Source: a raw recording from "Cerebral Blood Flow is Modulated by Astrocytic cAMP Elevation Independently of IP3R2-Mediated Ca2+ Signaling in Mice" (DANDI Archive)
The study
Astrocytes wrap the brain's blood vessels. The authors ask whether raising astrocyte cAMP changes vessel diameter, and whether this needs calcium release through the IP3 receptor type 2. In test mice, cortical astrocytes carry bPAC, a bacterial enzyme that makes cAMP under blue light.

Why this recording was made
It is one of many and was not chosen for what it shows. It is from the control group compared with bPAC mice; exactly what these controls express besides the indicator is not stated. A 10-week-old female C57BL/6j mouse under ketamine-xylazine is filmed over somatosensory cortex with a one-photon macroscope. A red astrocyte calcium indicator brightens as calcium rises; vessels are dark and single cells are not resolved. Left: fluorescence at fixed contrast. Right: smoothed change from the first 14 s (mid-grey none, white brighter, black dimmer, limits ±20%). Blue light is on from 14.2 to 15.2 s; an even flash then is light leaking into the camera. The clip covers 0 to 89.4 s in 150 frames, about 0.6 s apart, each averaging 3 raw frames, from part of a longer recording. Scale is not recorded. Blood volume, movement and bleaching also alter brightness; motion and bleaching are uncorrected.

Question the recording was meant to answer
In a control mouse, does cortical fluorescence change after a blue-light pulse, and if so where and when?

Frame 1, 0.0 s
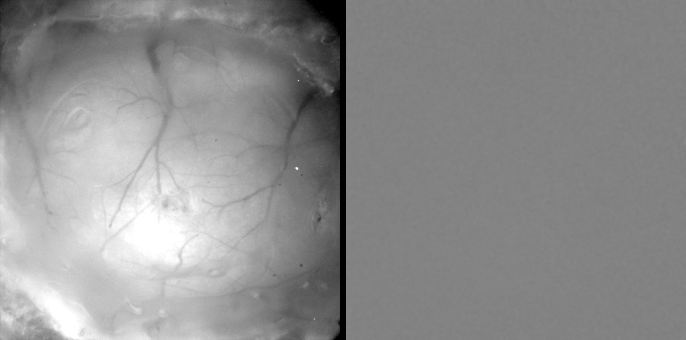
Astrocytes tile the cortex and press their endfeet against its blood vessels, so they can both sense neural activity and influence vessel tone. In astrocytes generally, Gq-coupled receptors generate IP3, which opens IP3 receptor type 2 on the endoplasmic reticulum and raises cytosolic calcium; cAMP is a separate messenger that may intersect with this pathway. The study uses bPAC to raise cAMP with blue light. This control animal tests what the pulse does without that enzyme, presumably through heating, a sensory or vascular response to the light, or a direct effect on the indicator, since some red calcium indicators are altered by blue light.

Now, before the pulse, the astrocyte population is at rest: the change map is almost uniformly at its no-change level, with no local calcium event. Ketamine-xylazine probably helps keep it quiet, as anaesthesia suppresses astrocyte calcium signals in other work. Pooled indicator fluorescence fills the exposed cortex, and branching surface vessels stand out because haemoglobin absorbs light. The especially bright patch of cortex need not have higher calcium; denser indicator expression or uneven illumination could explain it. Because blood absorbs this signal, a later dimming could mean more blood volume rather than less calcium.

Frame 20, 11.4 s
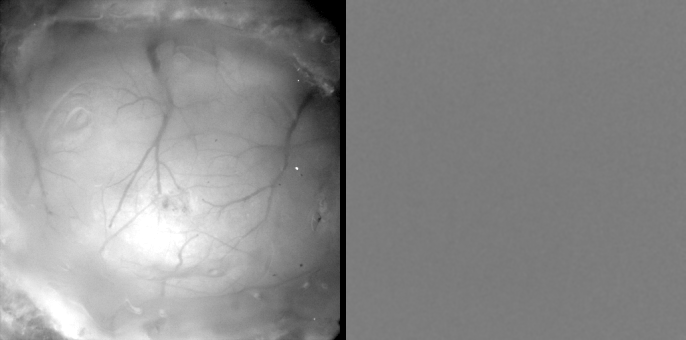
The astrocyte population stays at rest through the last seconds before the pulse. No patch of cortex brightens or dims on its own, and no calcium wave crosses the field, so any spontaneous events are too small or too scattered to survive pooling over many cells. The surface vessels keep their course and apparent width, giving no sign of a large change in tone at this resolution.

The signal does drift down, by about 1.2% over central cortex since the start and about half as much at the window margin. A loss weighted toward the indicator-bearing tissue fits bleaching better than a simple change in lamp output. It comes partly as a dip from about 10 s, when the larger vessels are very slightly darker than the cortex beside them, so a small rise in blood content probably contributes; a slight calcium fall cannot be excluded. The drift sets the practical baseline: a response to the blue light should exceed it, outlast the light-leak flash, and preferably have a spatial pattern that follows the tissue.

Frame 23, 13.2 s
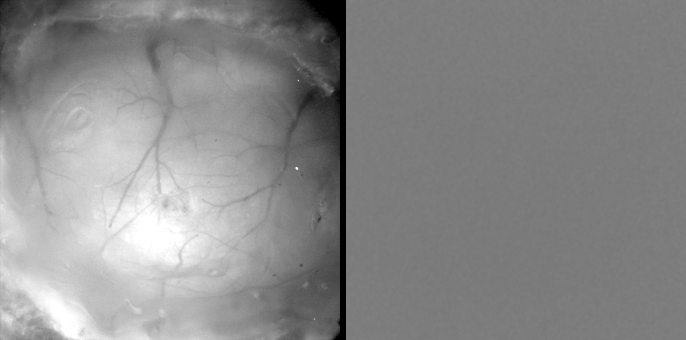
The astrocyte population does not visibly change in the last two seconds or so before the blue light: no single patch of cortex departs from the rest, and the surface vessels keep their calibre and branching as far as this resolution shows. The slow dimming reaches about 1% below the reference average in central cortex at 12.6 s and then recovers slightly. It remains about twice as deep over cortex as at the margin, so bleaching with small changes in blood content explains it better than uniform illumination drift, and it gives no separate evidence of falling astrocyte calcium.

Because these seconds belong to the reference period itself, the nearly flat map says only that pooled calcium and blood volume are close to their own recent average. It does not say that calcium is low in absolute terms, or that individual astrocytes and their endfeet are silent. The tissue therefore enters the pulse on a slow downward drift of about 0.1% per second, with no spontaneous calcium event under way that could be mistaken for a response to light.

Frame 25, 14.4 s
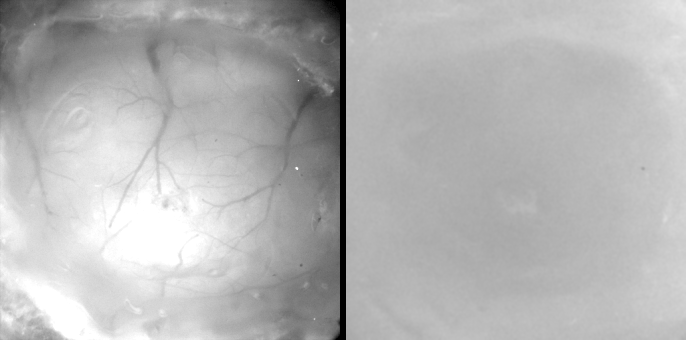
The cortex is now under blue light, and nothing in this frame can be credited to astrocyte calcium. The signal jumps by roughly 8-10% over the tissue within a single frame, with no spreading front. Calcium release through IP3 receptors would more plausibly build over a second or more, starting in patches. The rise also extends beyond the exposed cortex: the window margin gains proportionally more than the tissue, as does the mottled spot beside the brightest cortex. That fits the expected light leak, weighted by how strongly each surface reflects blue light. Blue-excited autofluorescence or a direct effect on the indicator could add to it, and a small early calcium rise would be hidden beneath.

The surface vessels keep their calibre. The smaller brightening in the frame just before the jump, about 1.3-1.8%, already carries the same pattern, strongest at the margin, at about 15% of the full size. It is therefore the leading edge of the pulse rather than baseline wander, and it too is not a tissue response. The useful test is what remains once the light goes off.

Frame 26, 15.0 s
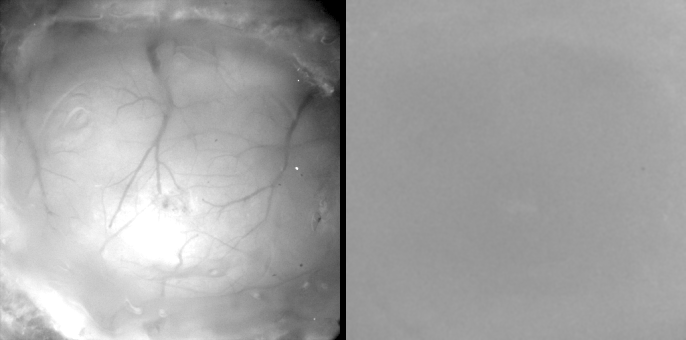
The astrocyte population still shows no separable calcium response. The excess signal over the cortex falls by about half within one 0.6 s step, to roughly 4-5% above baseline, and it falls everywhere at once. Astrocyte calcium generally takes seconds to clear through pumps and reuptake into the endoplasmic reticulum, so a drop this fast and even is not the decay of a calcium event. The pattern shrinks while keeping its form, with the window margin and the mottled spot still gaining more than the tissue around them. This fits light leak in a frame that averages lit and unlit raw frames as the pulse ends at 15.2 s.

The remaining brightening therefore cannot yet be read as calcium, although a small rise could still be hidden in it. The surface vessels keep their calibre, and no vascular pattern emerges in the map, so blood volume gives no visible sign of an immediate response to the light.

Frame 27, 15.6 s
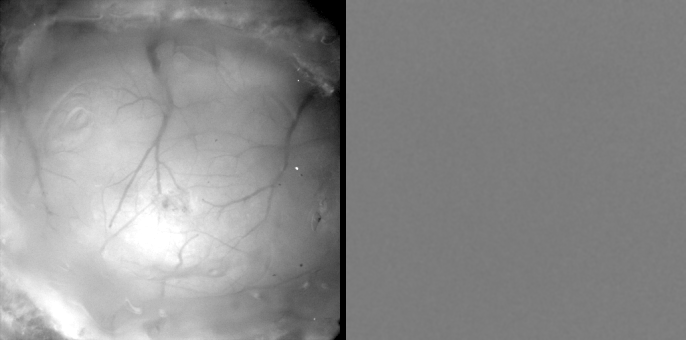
The astrocyte population shows no calcium response outlasting the pulse. With the blue light off, the cortex, window margin and mottled spot all return together to within about 1% of baseline in one 0.6 s step. This confirms that nearly all of the earlier brightening depended on the light being on, as leak would. A pooled calcium rise of several percent hidden beneath it should still be visible now, because astrocytes generally clear calcium over seconds.

The return also argues against a lasting direct effect on the indicator: blue light can photoactivate some red calcium indicators in other work, but any such change here was either small or gone within a fraction of a second.

The vessels keep their calibre and leave no imprint on the map, so blood volume has not visibly shifted. Only about 1.4 s has passed since light onset, however, and vascular or IP3-driven astrocyte responses can take several seconds, so a delayed change remains possible.

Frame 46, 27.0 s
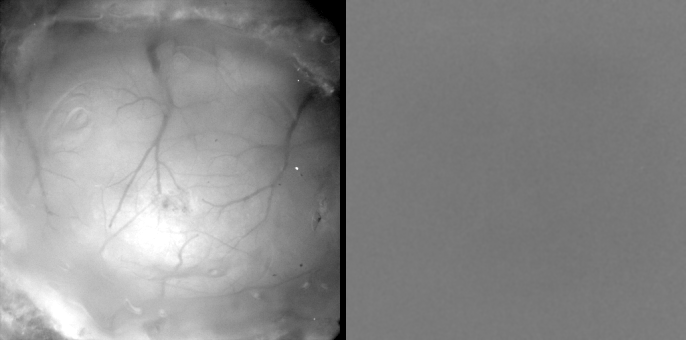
The astrocyte population produces no delayed calcium rise in the nearly 12 s after the pulse: no patch of cortex brightens and no wave spreads. This window is long enough for the slower responses left open earlier, whether IP3-driven release or a cAMP-linked effect, so any that occurred were too small or too scattered to show in the pooled signal.

The cortex instead dims by about another 1%, unevenly in time, with a pause to 20 s and a further fall by 23-25 s. At about 0.08% per second it is no faster than before the pulse. The loss is deepest over central cortex and a patch beside the upper central vessel, and less than half as large at the margin. Bleaching of the indicator is a likely main contributor; blood volume or a slight fall in resting calcium could add to it.

The vessels do leave a faint imprint. From about 2-3 s after the pulse the central and dark-edge vessels are some 0.2% less dimmed than the cortex beside them, just outside their earlier range, with no clear change in calibre. Slightly less blood in them is one explanation. This is opposite to the dilation that blue light can cause in mice lacking light-sensitive proteins (PMC5290324), and one coincidence does not prove a light response.

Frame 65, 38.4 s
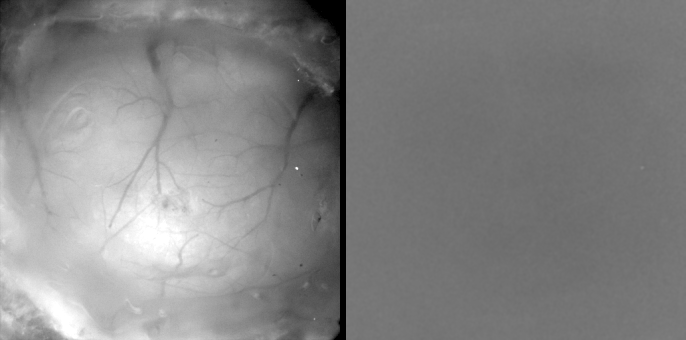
The astrocyte population still shows no calcium rise, now about 23 s after the pulse ended. No patch brightens and no wave crosses the cortex, so the search for a delayed response has been extended without finding one at this resolution.

The tissue signal instead keeps sinking gradually, losing roughly another 1% to reach about 2.5% below baseline in central cortex and about half that at the window margin. Gradual bleaching, strongest where indicator-filled tissue receives most light, would probably produce this. A slow fall in resting calcium or more blood in unresolved capillaries remains possible, and this single signal cannot separate them.

The surface vessels show no clear change in calibre. The central vessel, its branches and the dark-edge vessel stay faintly less dimmed than the cortex beside them, by about 0.15-0.25%; in the central vessel the contrast fades near 33 s and returns. So small and variable a difference does not establish constriction, though slightly less blood in these vessels could cause it. The continued, wave-free decline of the cortex looks like the earlier drift, not a new response to blue light.

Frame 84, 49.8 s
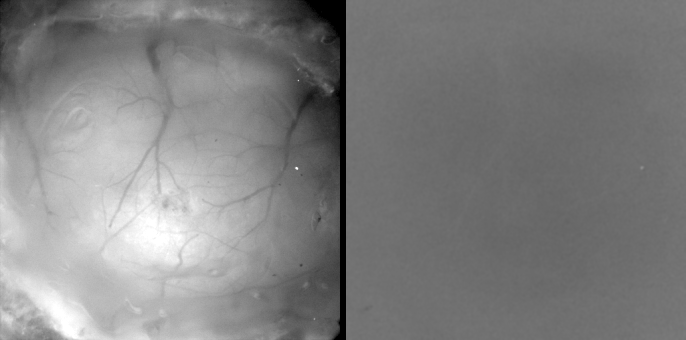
The astrocyte population still produces no calcium rise about 35 s after the pulse: no patch of cortex brightens and no wave crosses it. The slow dimming continues without a large step, taking central cortex to roughly 3.5% below baseline, while the window margin loses about half as much. Bleaching remains the likeliest main cause, though falling resting calcium or more capillary blood could add to it.

The lighter lines along the central vessel, its branches and the vessel near the dark window edge strengthen a little, to about 0.2-0.3%, so these vessels go on dimming less than the cortex beside them. Bleaching could produce this if light over vessels includes more background that does not bleach. Slightly less blood in the vessels, or a small focus change, could too, but no clear narrowing is visible. Dilation should instead darken the vessels and their edges, so the pattern gives it no support. The slow strengthening has no new relation to the blue light; it continues a contrast already present soon after the pulse.

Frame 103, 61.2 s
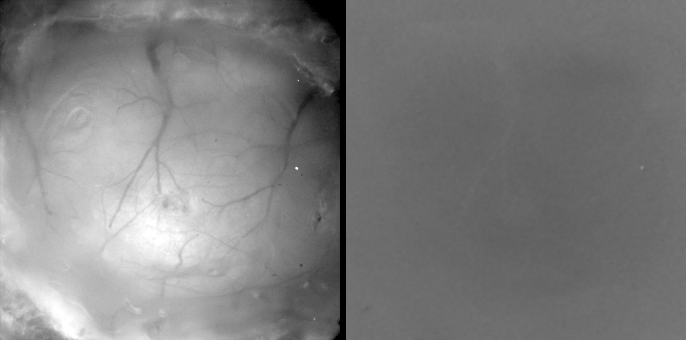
The astrocyte population remains without a visible calcium rise 46 s after the pulse: no patch of cortex brightens and no wave crosses it. The slow dimming continues, adding about 0.7% over these 11 s to reach just over 4% in central cortex, with no step that would suggest a late response to the blue light.

The central vessel, its two main branches and the dark-edge vessel now stand out more clearly as lines that have dimmed 0.25-0.45% less than the cortex beside them. The mottled spot below the branches shares this weaker dimming. Because this spot is not simply a vessel, its behaviour supports some contribution from bleaching: both places probably contain less indicator light and more background that does not bleach. Bleaching may not be the whole cause. In another recording of this mouse, a comparable loss of signal came with a much weaker vessel pattern, so slightly less blood in the vessels probably adds to it here. Their apparent width has fallen by no more than about 2%, too little to establish constriction.

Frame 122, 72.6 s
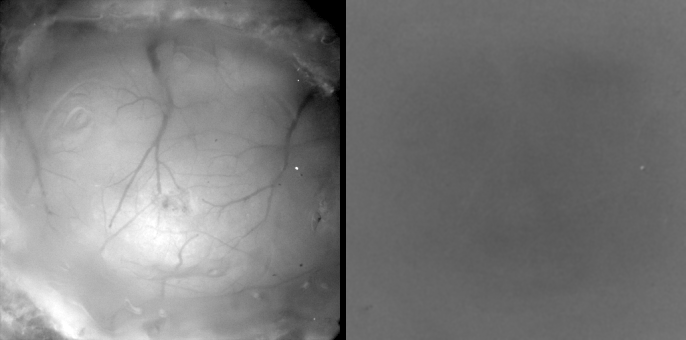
The vessels now darken briefly, probably by filling with slightly more blood. Until about 71 s the central vessel, its branches and the dark-edge vessel stood out as less-dimmed lines. Between 70.8 and 72.6 s the whole field drops by 0.7-0.8%, and these vessels fall about 0.2% further than the cortex beside them, roughly halving their contrast. An even drop alone could be a change in illumination, but that would not alter the balance between vessel and tissue, and bleaching cannot reverse within 2 s. Extra blood absorbing more light, through breathing, blood pressure or slow vasomotion, would darken both; a small focus change is less likely but possible. No calibre change is resolved, and at 56 s after the pulse nothing ties this dip to the blue light.

The astrocyte population still shows no calcium rise: no patch of cortex brightens and no wave crosses it. Beneath the dip the slow dimming continues, to about 5.3% in central cortex and 2.8% at the margin, and still fits bleaching as its main cause.

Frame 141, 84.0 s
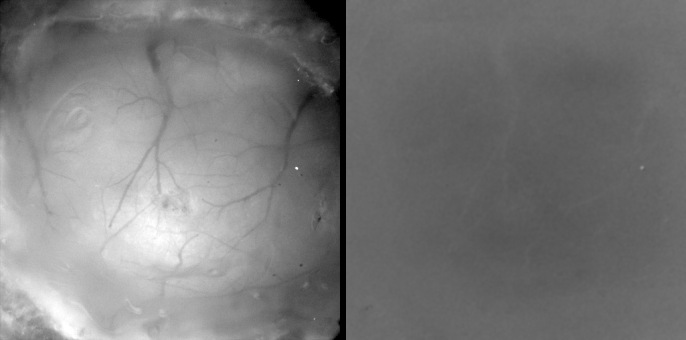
The vessels recover from their brief darkening. By about 76 s the field has brightened back by about half a per cent, and the central vessel, its branches and the dark-edge vessel have regained their full contrast of roughly 0.3-0.6% as less-dimmed lines. They keep it to 84 s, joined by the short vessel crossing the brightest cortex. A dip that reverses within about 5 s, in the vessels more than in the tissue, supports a passing rise in blood content rather than bleaching. The lasting part of the pattern is separate: less bleachable background over vessels could supply some of it, and slightly less blood in them than at the start could supply the rest. A sideways shift alone should leave paired light and dark edges, which are not seen. The vessels' apparent width stays within about 2% of its starting value, so constriction is not shown, and nothing ties these changes to the blue light.

The astrocyte population still shows no calcium rise 69 s after the pulse, and no wave crosses the cortex. Central cortex ends near 5.5% below baseline, little changed since 73 s, with the margin losing about half as much.

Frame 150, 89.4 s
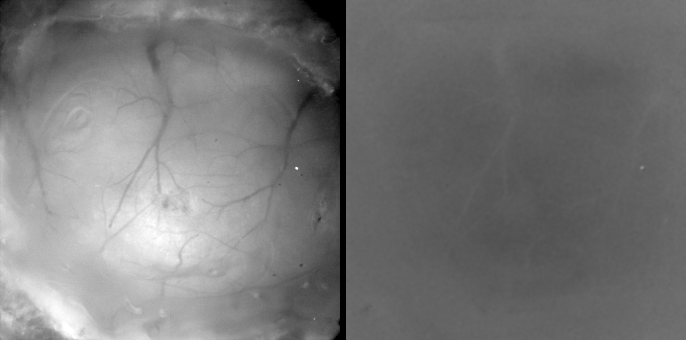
The astrocyte population ends the clip without a visible calcium rise 74 s after the pulse: no patch of cortex brightens and no wave crosses it. Dimming resumes by about 0.5%, mostly between 84 and 86 s, leaving central cortex about 6% below baseline and the margin about 3%, still most simply explained mainly by bleaching.

The central vessel and its branches lose a little contrast by about 87 s, then sharpen by 89.4 s as less-dimmed lines, with the short vessel crossing the brightest cortex also showing. This matches the earlier waxing and waning: probably a slowly accumulated difference between vessel and tissue, modulated by changes in blood content. Slightly less blood in these vessels than at the start is possible. Their apparent width is only a few per cent smaller at most, less than this resolution can firmly establish.

For this control, then, the only large change timed to blue light is the flash, attributable mainly to leak. The first faint lightening of the vessels came within about 3 s of the pulse and cannot be firmly linked to it or separated from it. Small, scattered or endfoot-confined calcium signals could escape pooling, and a weak slow response could hide within the drift, which began before the pulse.

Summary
Astrocytes cover the brain's vessels with endfeet. In other work, receptors that generate IP3 release astrocyte calcium through IP3 receptor type 2, while cAMP is a separate messenger that may interact with this pathway. This control tests what blue light does in an animal outside the bPAC group.

From 0 to 13 s the pooled astrocyte signal showed no event, only a drift of about 1.2% over central cortex and half that at the margin. At 14.4 s it jumped by roughly 8-10% over tissue, and by about 11% at the margin. It halved by 15.0 s and was back at its pre-pulse level at 15.6 s. The excess adds up to about 1 s of light, so it fits leak, not calcium release and clearance.

The astrocyte population then showed no calcium rise or wave. Central cortex dimmed gradually, by about 2.5% at 38 s and 6% at 89.4 s, probably mainly through bleaching. Vessels dimmed slightly less than cortex, faintly from about 17 s and more clearly later, without a clear calibre change. Near 72 s they darkened briefly with the whole field.

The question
No calcium-like response to the pulse is visible anywhere in the cortex. The only large change timed to the light is the flash at 14.4 and 15.0 s, over tissue and margin alike, gone at 15.6 s. Fluorescence does change later, as a loss deepest in central cortex (27.0, 61.2 and 89.4 s), but it proceeds no faster after the pulse than before. In a bPAC mouse from this dataset, by contrast, cortical signal kept rising after the light went off, to nearly 40%.

One small exception is vascular. Within about 3 s of the pulse the larger vessels became some 0.2% less dim than the cortex beside them. The same mouse showed nothing similar in another 1 s pulse recording, so a chance change in blood content is more likely than a light effect. It runs opposite to the dilation that blue light can cause in naive mice (PMC5290324).

The movie answers partly. It argues against a large, lasting or spreading response in this mouse, but a brief signal under the flash, scattered endfoot events or a weak slow change within the drift could be missed. One animal cannot represent the control group: another control mouse also showed no rise, but a third brightened locally by about 1% for several seconds on an unsteady baseline.

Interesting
1. The central vessel and its branches dim less than neighbouring cortex (61.2 and 89.4 s), with contrast that waxes and wanes. A later recording of the same mouse lost as much signal with only a third of this contrast, so bleaching alone is unlikely to explain it; less blood in the vessels probably contributes. The drop at 71-73 s, reversed in the vessels by 76 s, probably reflects a passing rise in blood content. I am confident of the pattern, moderately of the cause. An absorption channel recorded alongside, with blood pressure and respiration, would test this.

2. Central cortex loses more signal than the margin, most where it was brightest, with a second patch beside the upper central vessel that recurs in other recordings of this mouse. A 200 ms pulse was accompanied by the same loss, so it does not scale with the blue light. Uneven bleaching is likely; regional blood volume or falling resting calcium is possible. My confidence in bleaching is moderate. Varying excitation power, and adding a calcium-insensitive red fluorophore and haemoglobin imaging, would separate them.

3. The astrocyte population shows no spontaneous wave in 89 s; after the pulse no patch departs from the field-wide trend by more than about 0.4%. Anaesthesia probably suppresses activity, though pooling could hide small events. I am confident only that no large event occurred. Awake imaging of the same mouse and two-photon imaging of single astrocytes would test this.

